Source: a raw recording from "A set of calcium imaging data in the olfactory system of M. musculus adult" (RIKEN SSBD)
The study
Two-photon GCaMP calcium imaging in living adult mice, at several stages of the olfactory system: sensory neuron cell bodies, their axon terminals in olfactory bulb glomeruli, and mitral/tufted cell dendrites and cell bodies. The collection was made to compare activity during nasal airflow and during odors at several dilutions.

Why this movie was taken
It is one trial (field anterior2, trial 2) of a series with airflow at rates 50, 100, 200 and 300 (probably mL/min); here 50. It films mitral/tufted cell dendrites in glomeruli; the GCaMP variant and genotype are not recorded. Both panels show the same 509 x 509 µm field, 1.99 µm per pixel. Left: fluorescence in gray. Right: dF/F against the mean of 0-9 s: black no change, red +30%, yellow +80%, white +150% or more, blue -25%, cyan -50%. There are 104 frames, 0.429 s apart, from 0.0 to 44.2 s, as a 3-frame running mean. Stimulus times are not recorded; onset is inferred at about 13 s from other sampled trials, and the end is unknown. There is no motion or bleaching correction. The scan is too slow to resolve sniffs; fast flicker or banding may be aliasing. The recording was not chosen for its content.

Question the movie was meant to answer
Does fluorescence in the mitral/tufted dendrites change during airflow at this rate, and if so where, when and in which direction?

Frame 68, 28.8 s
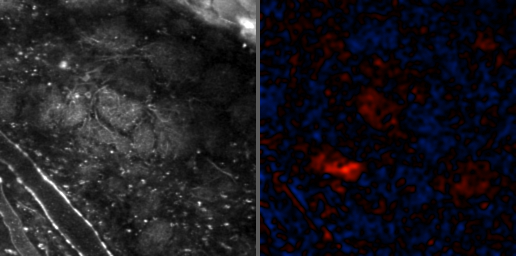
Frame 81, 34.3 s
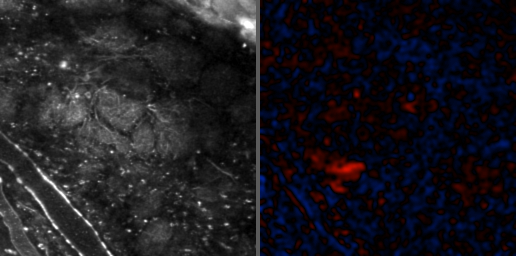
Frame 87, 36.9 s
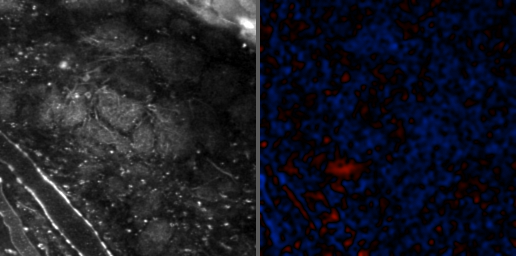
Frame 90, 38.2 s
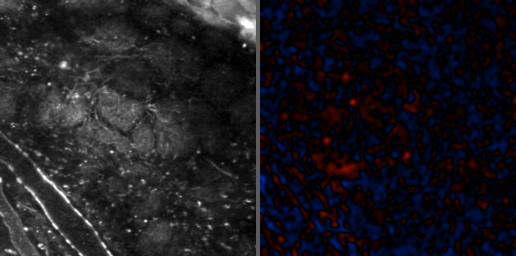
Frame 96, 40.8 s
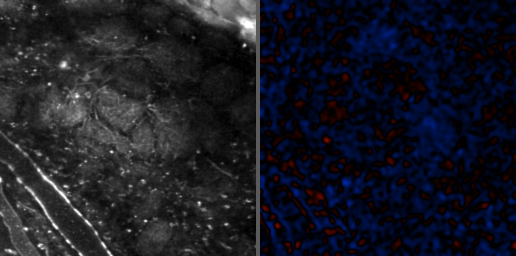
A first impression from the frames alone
One dim tuft stays active for about 13 s, starting long after the field-wide transient. The frames show a localized gain appearing at about 26.6 to 27.5 s, strongest near 30 s (core near +38% in the notes), and tapering slowly until about 40 s with no matching loss beside it. This is far longer than the clearance after onset, so continuing drive or repeated bursts is inferred. The notes report similar timing in other trials whatever the rate, which favors a delayed or offset response over spontaneous bursting. The patch lies next to a strip that responded strongly at onset, and its arm fades earlier, so it may contain two tufts.

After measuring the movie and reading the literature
Small bulb patch reactivates, probably after airflow stops
In a mouse olfactory bulb filmed while air was blown through the nose, one small dim patch of output-neuron dendrites flashed with its neighbours when the air came on, returned to or near its resting level, and then became active again for about 7 to 13 seconds in all six trials examined, starting 13 to 17 seconds after the air came on and probably a few seconds after it stopped.

The tests that would settle the cause, varied flow duration, no-flow trials, recorded breathing and imaging of sensory axons, cannot be made from these files. What follows concerns one patch in one field over six trials.

Mitral and tufted cells send tufted dendrites into olfactory bulb glomeruli, which receive nasal sensory axons, some responding to airflow alone. Nearly every tuft here brightens when air comes on at about 13 s. The question was whether one dim tuft becomes active again much later.

It does. A patch of about 105 by 52 µm joins the onset transient (+97%), falls slightly below baseline, rises again from 26.6 s to +38%, and is back to baseline by about 40 s, while its surround stays at zero. So it answers twice and is not a silent tuft waking late. The claim that an arm fades earlier fails.

The late rise occurs in 6 of 6 trials at rates 50, 100, 200 and 300. When the region is defined from five trials and measured in the sixth, it exceeds its surround by 8 to 27%, against a baseline SD of 1.3 to 2.1%. Nothing similar precedes onset. The running mean is too short to create it. Nearby puncta show that focus or position changes slightly, but they are similarly changed before and after the rise, and the patch without puncta still rises.

Timing points to the end of the flow, without proving it. In 3 of 6 trials the field plateau collapses at 24.0 s and the patch rises about 5 to 6 s later. In the three rate-50 trials no clear offset marker exists; remaining active regions fall between 22.3 and 26.6 s. Since every trial seems to have the same flow duration, a very delayed onset response remains possible.

The mechanism is untested. I first favoured rebound from inhibition, because the patch is below its surround during flow at rates 200 and 300, and a second, fainter late region is below baseline during flow in 6 of 6. But the patch hardly dips at rate 50, where its late rise is largest, and across the field suppression during flow does not predict late activity. Breathing changes after flow stops are a real alternative. Continuing drive versus repeated bursts is not resolved.

OFF responses and rebound in the glomerular layer are known for odours, in about 2% of responding glomerular regions, with duration tests (PMC3578271). What was not found in print is the airflow version with this long lag and course. The likely source paper (Iwata et al. 2017) could not be read and may already show it.

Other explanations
1. Very delayed ON response, 13-17 s after onset (about 17%). For: flow duration seems fixed, so onset and offset latencies cannot be separated; offset is not marked in the rate-50 trials. Against: the rise starts after the field collapse in the 3 trials that show one.
2. Breathing change, returning nasal drive or residual odour after flow stops (about 25%). For: the late signal is lumpy; a second region also rises; breathing not recorded. Against: the field mean stays near 0, so it would have to favour particular glomeruli.
3. Spontaneous burst (about 2%). Against: 6 of 6 starting at 26.6-30.0 s in the same place, none before onset.
4. Focus, motion or display artefact (about 3%). For: punctum contrast changes show some focus or position change, and axial drift was not measured directly. Against: those changes do not track the rise; in-plane drift at most 0.35 px in any movie; bounded shape, leave-one-out repeat.
5. Haemodynamic or glial signal (about 8%). For: near a large vessel, slow, genotype unrecorded. Against: bounded, not vessel-shaped, ordinary fast onset response; onset and late amplitude correlate over its pixels (r = 0.60), though not over the wider box (r = -0.05).

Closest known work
Nearest: PMC3578271 (opened), calcium imaging of mouse juxtaglomerular neurons. Same: OFF responses exist, in 3% of responding cells and 2% of 91 responding glomerular regions; duration tests show they follow offset; 4 of 7 inhibited neurons rebound. Differs: odour and not plain airflow, mostly juxtaglomerular cells; no earlier ON response in the same place and no 3-6 s lag in the text read. Left as new: only the airflow version, with an ON response, a quiet gap and a long late response in one mitral/tufted patch.
PMC3610170 (passages opened): mitral/tufted GCaMP2; apparent offset responses can come from sniff bursts in awake mice. Differs: odours.
PMC8059884 (passages opened): prolonged or slow glutamate increases onto mitral/tufted dendrites differing between glomeruli. Differs: no second rise after quiet, not airflow.
PMC3027679 (passages opened): rat bulb under varied nasal flow; continuous flow gives continuous mitral firing. No offset response in the passages read.
PMC13116878 (passages opened): airflow-driven responses vary between glomeruli; no offset passage found.
PMC4254087 (abstract only): spontaneous mitral bursts typically over 100 s; relevant to rival 3.

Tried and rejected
Rejected: in-plane drift, paired loss and repeated frames; selection of the outline from the main movie, by leave-one-out regions; punctum motion as the source, by removing puncta; pre-onset occurrence; two tufts with different decay.
Came out against my first reading: tile test of suppression followed by rebound, r about 0 in four of six trials; offset marker in rate-50 trials is scattered.
Inconclusive: shared bursts with the right-hand region (high-pass correlation 0.11-0.59, but patch-to-ring is 0.36-0.80, so field noise contributes). No rate effect is claimed: rate and trial number are confounded and the three rate-50 trials decline in order.
Processing: the 3-frame running mean (about 1.3 s) blurs timing by under a second and cannot create a 7-13 s event; each movie is a single plane and a single trial, not a projection or trial average; clips omit only the last 0.8 s. Undone detector offset means true percentages in dim tissue are uncertain.
All ten searches were used; an eleventh was refused.

